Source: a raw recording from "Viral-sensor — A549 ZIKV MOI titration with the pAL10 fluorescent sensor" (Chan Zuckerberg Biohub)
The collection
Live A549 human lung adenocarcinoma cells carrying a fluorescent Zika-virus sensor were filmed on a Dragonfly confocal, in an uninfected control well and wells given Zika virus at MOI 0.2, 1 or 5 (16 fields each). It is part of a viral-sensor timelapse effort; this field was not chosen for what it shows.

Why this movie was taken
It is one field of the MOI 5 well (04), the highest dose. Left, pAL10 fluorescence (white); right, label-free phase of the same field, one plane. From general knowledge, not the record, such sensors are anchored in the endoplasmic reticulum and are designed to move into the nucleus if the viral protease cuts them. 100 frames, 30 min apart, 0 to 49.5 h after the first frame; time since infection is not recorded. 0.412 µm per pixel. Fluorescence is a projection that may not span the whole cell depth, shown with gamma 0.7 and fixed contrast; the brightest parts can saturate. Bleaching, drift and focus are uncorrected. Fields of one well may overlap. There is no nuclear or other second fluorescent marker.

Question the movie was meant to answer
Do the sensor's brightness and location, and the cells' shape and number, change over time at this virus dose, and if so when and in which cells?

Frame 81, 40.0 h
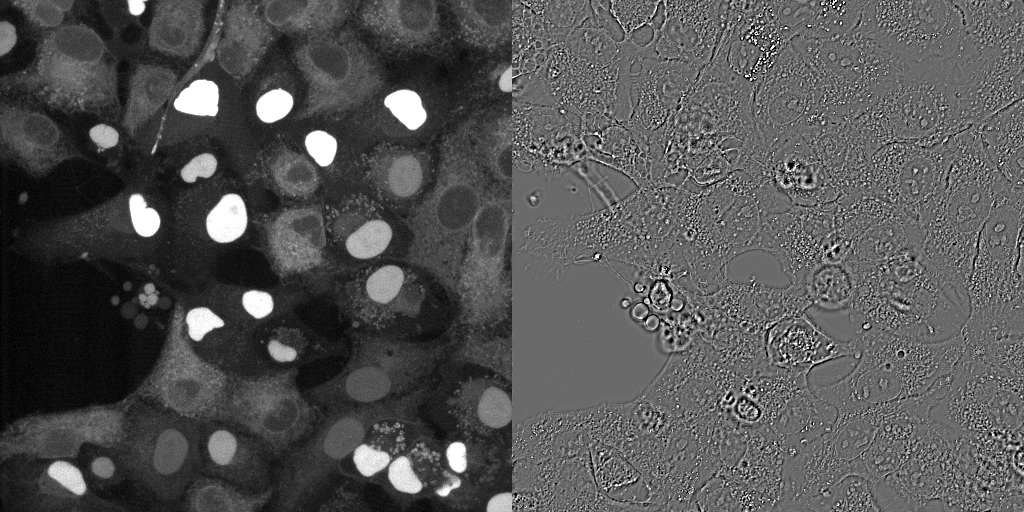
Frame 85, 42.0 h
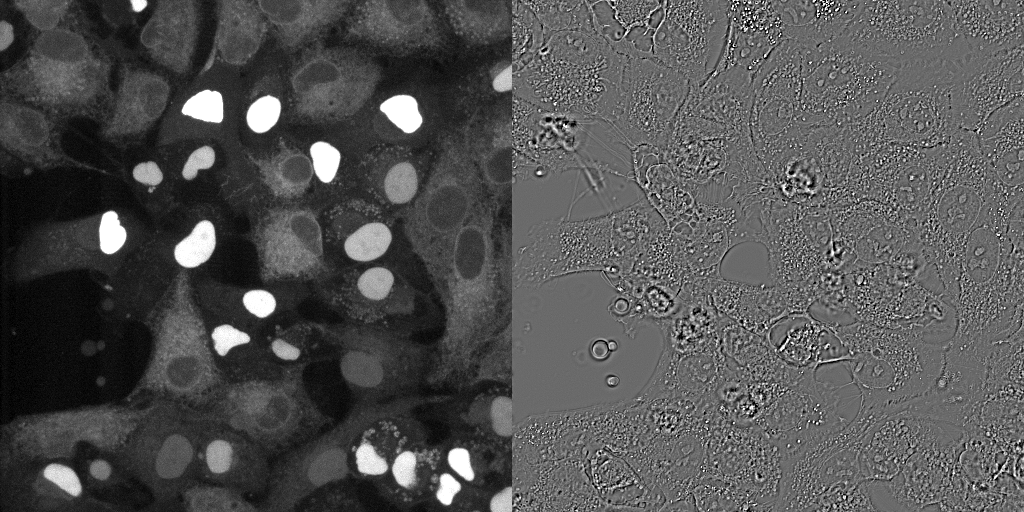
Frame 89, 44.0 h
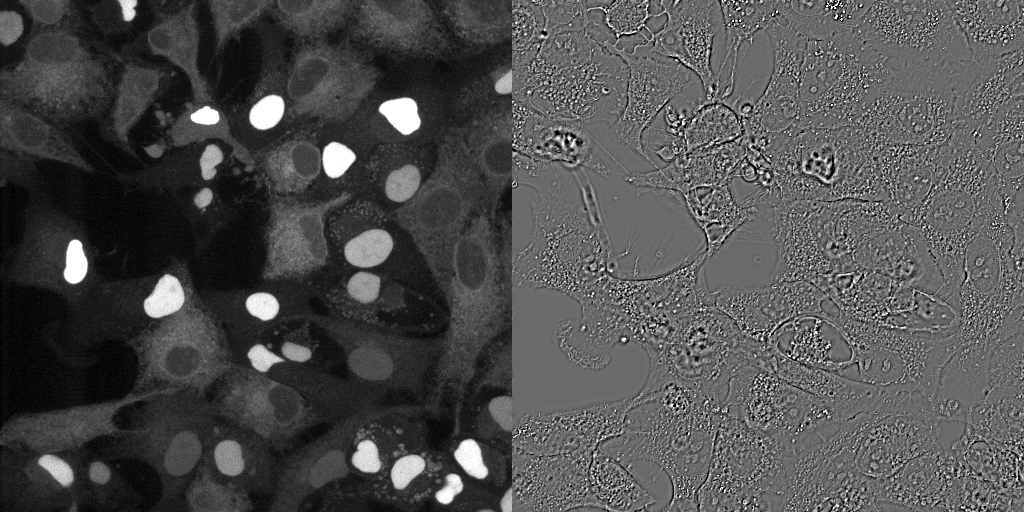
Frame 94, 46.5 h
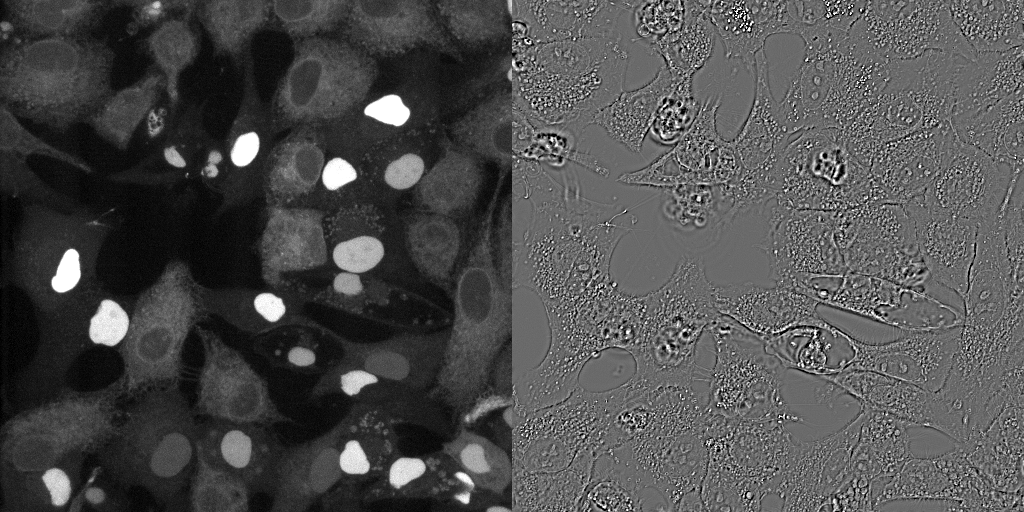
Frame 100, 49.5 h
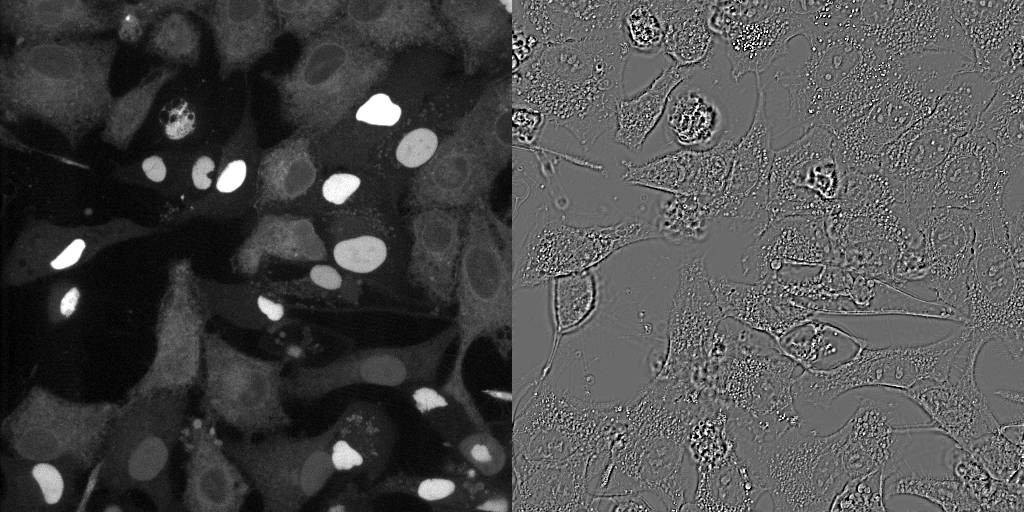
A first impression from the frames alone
A sensor-filled nucleus almost disappears as slivers, then returns as a full nucleus curled round a compartment. Seen: the notched nucleus loses profile at 43.5-44 h, is only small pieces at about 45 h, and is a sizeable curled nucleus again by 48-49.5 h, while the cell stays attached. Elsewhere in this movie, jagged or shrunken nuclei usually led to death. No clear cytoplasmic brightening accompanies the loss, unlike the three leaking cells, so the envelope probably held. Inference: swelling compartments squeezed or lifted the nucleus and then relaxed, so this vacuolation may be reversible. A nucleus leaving the imaged depth is the main alternative.

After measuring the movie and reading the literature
Two infected nuclei fade from view, then return
In a Zika-infected well, two neighbouring sensor-filled nuclei each shrank almost out of view and then returned at nearly their old size and brightness, probably because they were pushed out of the imaged depth, and one of them showed a brief glow in its cytoplasm that may be a short leak.

The tests that would decide this, nuclear volume and depth, cannot be run on a single projection, and a control by mitotic rounding was confounded. Two measurements also go against the account handed on.

First, it most likely joins two nuclei. The slivers at 45 h are nucleus B, oval with small dots beneath; the curled nucleus at 48 h is A, notched from the start. Both dip and return, 2 of 2: B from 539 to about 60 px and back to about 450, A from 621 to 123 and back to 540-560. The single-nucleus story needs both to cross 42 px in 30 min, where 95% of 304 linked steps were under 16 px. Areas do match across such a swap, so I leave it 10-15%.

Second, the cytoplasm does not stay dark throughout. Around A it rises from 0.040 to 0.070 at 47.5 h and falls to 0.045, while the nucleus dims and then refills; the field did not brighten (median ratio 1.03 for 13 nuclei). B shows a small rise, 0.036 to 0.047, far below the 0.100 to 0.219 of a leaking neighbour.

B's loss of over 90% of its signal therefore went neither into a brighter nucleus nor, in any matching amount, into the cytoplasm. At 44.5 h its cell is a rounded body with clear compartments and almost no fluorescence, and it flattens as the nucleus returns. Displacement out of the imaged depth is the simplest reading (about 60%). A third nucleus in this movie, seen only on both sides of a dark compartment and then nearly lost, fits the same reading; that cell later broke up.

A's glow, and two similar ones in a crescent nucleus of another field of the well that later leaked for good, could be brief envelope leaks that reseal. Such leaks are known in other settings (abstract only). But A's glow follows its minimum, and out-of-focus light from a displaced nucleus or a thicker cell could give the same signal. I give squeezing with a brief leak about 20%.

The limited-depth projection could itself have produced every dip here. Averaging or excerpting could not, since each step was followed in consecutive frames, though 30 min apart.

Two other MOI 5 fields, which may overlap this one, contain four nuclei of the crescent or notched kind. The control cannot test it. Zika vacuolization is known (PMC7508361); only the live time course in these few nuclei is left as new. It does not show that vacuolation reversed.

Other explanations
1. True reversible squeezing by compartments, with a brief envelope leak that reseals (about 20%). For: A's shell 0.040 -> 0.070 -> 0.045 with core 0.57 -> 0.46 -> 0.67; one other2 crescent doubled its shell at frames 83 (0.081 -> 0.136 -> 0.084) and 86 (0.071 -> 0.130 -> 0.068), with area halving, before a lasting leak at frame 94 (0.215). Against: A's brightening comes after its minimum (46.0 h) while its area is already growing; B shows only a small rise; the spilled amount was not measured; out-of-focus glow from a displaced nucleus, or a thicker cell, would also raise the shell.
2. A and B swap at 45.5-46 h (10-15%; an identity question that combines with any mechanism). For: matching areas. Against: crossing of about 42 px and final shapes.
3. Sensor wholly leaks and is re-imported (about 4%). Against: B's cytoplasm rises far too little.
4. Another nucleus moves in (about 5%). B is only a faint streak at 44.5 h.
5. Field-wide focus jump, bleaching or splice (about 3%). Against: small median change in other nuclei.
6. Edge-on turning during rounding (about 8%). It should brighten, not dim, the sliver in a full-depth projection; may combine with displacement.

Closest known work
Nearest opened for the compartments: PMC7508361 (passages). Zika-infected human myoblasts show strong vacuolization, nuclear alterations and paraptosis-like death, citing Monel et al. 2017 EMBO J (not found in search). Same: Zika and vacuoles. Differs: fixed cells; no nucleus followed through a dip. What is left as new is only that live time course.
PMC9555206 (passages): vacuoles in 217 of 247 Zika-infected neural progenitors, prevented by heparin. Differs: no reversal in single cells.
PMC13517270 (passages): toroidal Zika replication compartment beside the nucleus; no match for nuclear indentation terms.
PMC13288479 (passages): one-sided Zika replication vesicles in A549. Differs: fixed; nuclear profile not in the passages read.
PMC9640912 (passages): protease-released nuclear reporter, live imaging in dengue. Same sensor principle.
PMC13761373 (opening passages): nuclear blebs and ruptures followed with NLS-GFP. Same: sensor-like leak readout. Differs: no virus or vacuole in the passages read.
PMC8657813 (abstract only): transient interphase envelope ruptures from compression, resealed by ESCRT. It makes the brief leak a known kind of event. No searches remained to look for this in Zika infection.

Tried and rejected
Automated shrink-and-return search: caught A, missed B, many false hits (mitosis, dark-nucleus cells, six in the control); counts not used as rates. Automated brief-glow search: 1 hit in 573 nucleus-triplets in main (the fatal leak), 2 in 516 in other2 (frames 74 and 84), 0 in 486 in other4. It missed A at frame 96 and the other2 crescent at 83 and 86, so it is not a sensitive test and its zeros mean little; the frame 74 hit is at the position of that crescent but was not checked by eye, and the frame 84 hit (shell 0.037 -> 0.063 -> 0.038) is at about the place of the other2 nucleus of frames 75-87. Depth test by mitotic rounding: confounded. My first report said there was no cytoplasmic rise and that leaks here always end in death; a check went against both, and they are withdrawn.

